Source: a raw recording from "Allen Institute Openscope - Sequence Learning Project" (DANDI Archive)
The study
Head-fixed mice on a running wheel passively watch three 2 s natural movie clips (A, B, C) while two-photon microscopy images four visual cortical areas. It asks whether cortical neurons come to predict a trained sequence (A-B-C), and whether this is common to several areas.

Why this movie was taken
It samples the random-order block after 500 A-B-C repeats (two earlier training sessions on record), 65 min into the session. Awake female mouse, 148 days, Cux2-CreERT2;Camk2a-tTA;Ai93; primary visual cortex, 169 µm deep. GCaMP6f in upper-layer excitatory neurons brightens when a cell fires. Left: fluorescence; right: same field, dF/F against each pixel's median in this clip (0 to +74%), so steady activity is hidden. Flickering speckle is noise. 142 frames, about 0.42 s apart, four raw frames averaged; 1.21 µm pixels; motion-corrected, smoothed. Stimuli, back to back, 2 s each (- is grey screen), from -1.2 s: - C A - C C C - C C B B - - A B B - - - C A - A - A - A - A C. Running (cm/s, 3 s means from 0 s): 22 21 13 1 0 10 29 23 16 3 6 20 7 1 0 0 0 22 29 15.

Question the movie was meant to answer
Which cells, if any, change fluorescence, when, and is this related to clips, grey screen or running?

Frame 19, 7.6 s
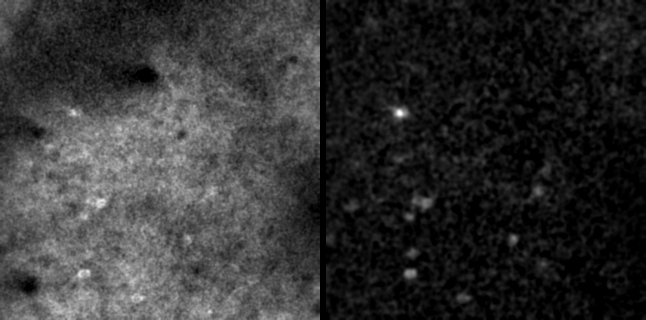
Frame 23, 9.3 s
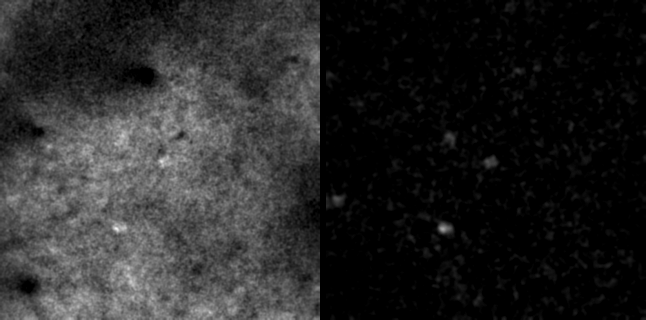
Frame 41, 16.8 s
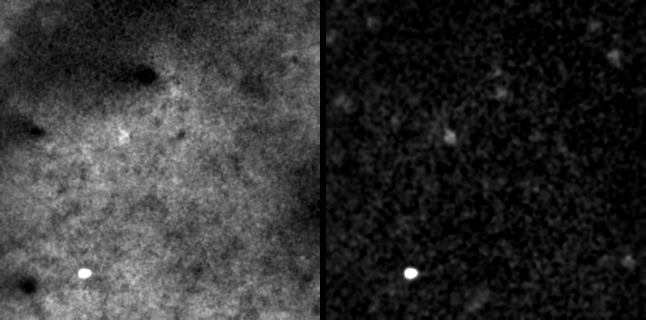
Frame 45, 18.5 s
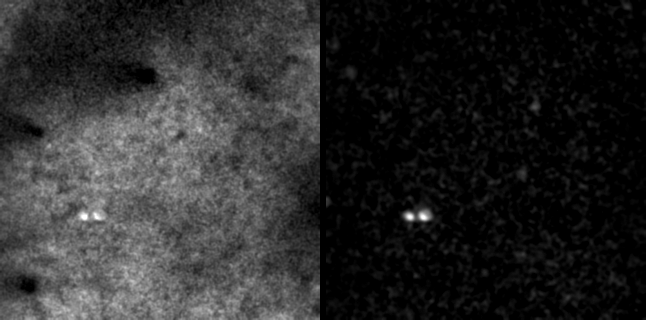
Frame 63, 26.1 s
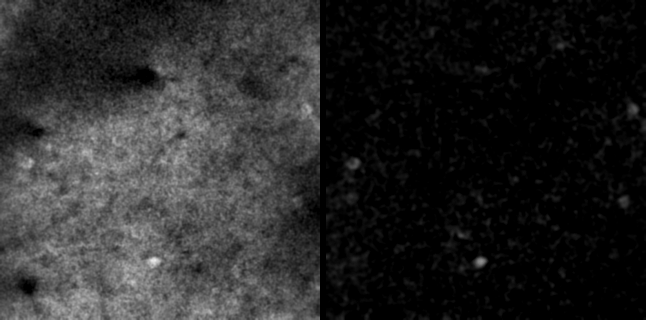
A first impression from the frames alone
Two sets of C-responsive neurons may swap with running: the pair in running Cs, the main C neuron mostly in slow or still Cs. Frames: both cells of the adjacent pair fire late in C at 2.1-2.5 s (mean running 22 cm/s) and 18.1-18.5 s (10 then 29 cm/s). One fires alone at 8.4 s (13 cm/s). The pair is silent in the slow Cs (8.8-12.8, 14.8-16.8, 38.8-40.8 s). The main C neuron does roughly the opposite: absent in the first, running C; saturated about 10.5-13 s at near standstill, at 16.8 s as running resumes, and at 40.0-40.8 s while slowing; gone by 18.1 s and not visible 0.5 s into the last C (15 cm/s). Inference: unreliable C responses may be two state-gated routes to the same clip, not random variability. Exceptions: the main neuron fires around C onset at 6.7 s with the mouse running and is silent at 9.3 s with it nearly still. Running covaries with time and preceding clip, and trials are few.

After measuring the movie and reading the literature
Clip responses differed between faster and slower trials
In one minute of one mouse's visual cortex, two neighbouring cells answered a repeated film clip only in its three fastest-running showings out of seven, while a third cell leaned the other way, which fits known effects of running but is too few trials, and contradicted in part on another day, to show two separate routes.

The first reader saw two groups of C-responsive cells trading places with running. The activity is real. A check measured three cells with neuropil subtracted. The right cell of the pair fires once, 1.6-1.7 s into clip C, in three of seven showings, about 0.5 dF/F against noise of 0.026. Its left neighbour joins it each time but is less selective, rising also in a running A clip near 57 s. The main cell answers several Cs without a fixed phase and is clipped by the display.

The order by speed holds within this minute: the pair fires in exactly the three fastest of seven Cs, and the main cell leans the other way. Exact tests give p=0.024 (right), 0.14 (left) and 0.088 (main), uncorrected for hand-picking. It is not a clean swap: both groups respond in the C at 6.8 s.

These cells are part of a wider tendency. Nine or ten of 17 intermittently C-responsive ROIs sort perfectly by speed, about 1.1 expected. Population patterns grow less alike as speeds differ, for C, A, B and grey, when labels are shuffled. This is weaker under a test that keeps the slow course of running: p is near 0.05 for C, A and grey and 0.18 for B; for C it fades to 0.08 once the three cells are dropped. The later same-field movie did not repeat it. So state dependence is likely, not shown.

Focus change is unlikely to dominate, since the B cell beside the main cell is equally bright fast and slow and residual shifts are at most 0.3 px, though a small axial shift remains possible. Gaze and pupil cannot be checked.

Two other movies show the same tissue, registered at local correlations of 0.82-0.93. In one, with the mouse still throughout, a spot at or 4-5 px from the right pair cell answers four of five Cs at nearly the same phase (circular-shift p=0.007). It may be a neighbour, but it weakens the idea that running is required. The main cell's position is silent in both, so stillness is not enough for it, unless the cell has left the plane.

No source paper was found. The nearest result I opened is close: V1 responses to a repeated movie change with running and pupil (PMC9481246). What is new here is only an example. I rate ordinary state dependence plus sparse unreliable responses about 55%, chance selection about 27%, and dedicated routes about 3%.

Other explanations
1. Chance plus post-hoc selection on unreliable responses (about 27%). For: seven trials, uncorrected p of 0.024 to 0.14; co-response in C6.8; borderline circular-shift tests; no repeat in rec_16015426. Against: separation exceeds label-shuffle expectation at all five thresholds tried.

2. Gaze or pupil shift accompanying running (about 8%, and could sit inside the best explanation). For: natural clips have local content and the right cell is phase-locked. Against: grey-screen patterns also tend to group by speed. No eye data, so untested.

3. Brain or focal movement with running (about 5%). For: image structure on a running axis correlates with speed in held-out frames, r=0.51; first component r=0.53. Against: in-plane residual at most 0.3 px, uncorrelated with speed; two independent run-minus-still images correlate only 0.07; the B cell 16 px from the main cell reaches 0.62-0.65 fast and 0.61-0.62 slow. A small axial shift is not excluded.

4. Two dedicated state-gated routes to clip C (about 3%). For: the ordering in this minute. Against: co-response in C6.8; a spot at or beside the right pair cell answers C in a still mouse (0.22, 0.26, 0.03, 0.16, 0.16; circular-shift p=0.007), though it lies 4-5 px from the predicted place, so it may be a neighbour; one of six slow or still Cs in rec_16015426 has it too (0.26); the main cell's position stays at or below 0.12 in both same-field movies despite slow or still Cs, unless it is out of plane.

5. Preceding stimulus. Pair responses follow grey, grey, C; failures follow C, C, grey, grey, so it does not sort them (record).

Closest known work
Nearest: PMC9481246 (opened by passages). Same: V1 population responses to repeats of one natural movie become less alike when pupil or running changes, in Allen data. Differs: Neuropixels, 30 s movie, hours, many units, no named swapping cells. What is left as new here is only the example: two neighbouring cells phase-locked late in a 2 s familiar clip on its three fastest showings.

PMC8967903 (opened by passages): same: two-photon Allen data; every region, V1 included, has many cells tuned up and many tuned down by running, natural movies included. Differs: speed tuning and decoding rather than a swap within one clip.

PMC13082715 (opened by passages): same: locomotion can change the response to specific stimuli, not only whole-cell gain. Differs: modelled orientation and speed tuning.

PMC11888233 (opened by passages): same: L2/3 cells differ in locomotion modulation; 89.3% of the locomotion-tuned ones gain. Differs: spatial modules in V1 and other stimuli.

PMC8397750 (opened by passages): same: V1 movie responses are episodes fixed in time with variable gain, like the right pair cell. Differs: across weeks; whether behaviour explains heterogeneous gain is left unclear.

PMC5289925 (abstract only): distinct, mostly stable locomotion modulation per neuron over 14 days.

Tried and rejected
Could processing have made it?
- The right panel subtracts each pixel's median within this clip, so it hides steady activity; I measured the left panel instead.
- Display clipping makes the main cell's amplitudes lower bounds but does not create or remove events. Four-frame averaging blurs onsets by about 0.4 s, so the order around the 10.8 s onset is uncertain.
- Running is known only as 3 s means; the interpolated speed per C is approximate, and changing the averaging moved the count from 10 to 9 of 17.
- The excerpt is one minute of a block; only seven complete Cs. This choice of minute could have produced the ordering.

Other checks
- Drift: residual at most 0.3 px, uncorrelated with speed.
- Cross-talk: the B cell 16 px away stays quiet in the main cell's C responses, and the reverse. It does rise once (0.39) at 58.9 s.
- Field average versus running: r=-0.07, so no simple global gain.
- Dropping the running-active cell near (155,261): C r=-0.52, circular-shift p=0.049. Dropping the three cells: p=0.08.
- Duplicate ROIs: thinning to 10 px keeps 78 of 80 and changes nothing.
- Reference mice near rest: C similarity is low anyway (0.04 and 0.07), so unreliability needs no running; ROI noise differs between movies.
- The left pair cell's position in rec_16015378 is active at 26-27 s and elsewhere, but spots merge there, so identity was not claimed.

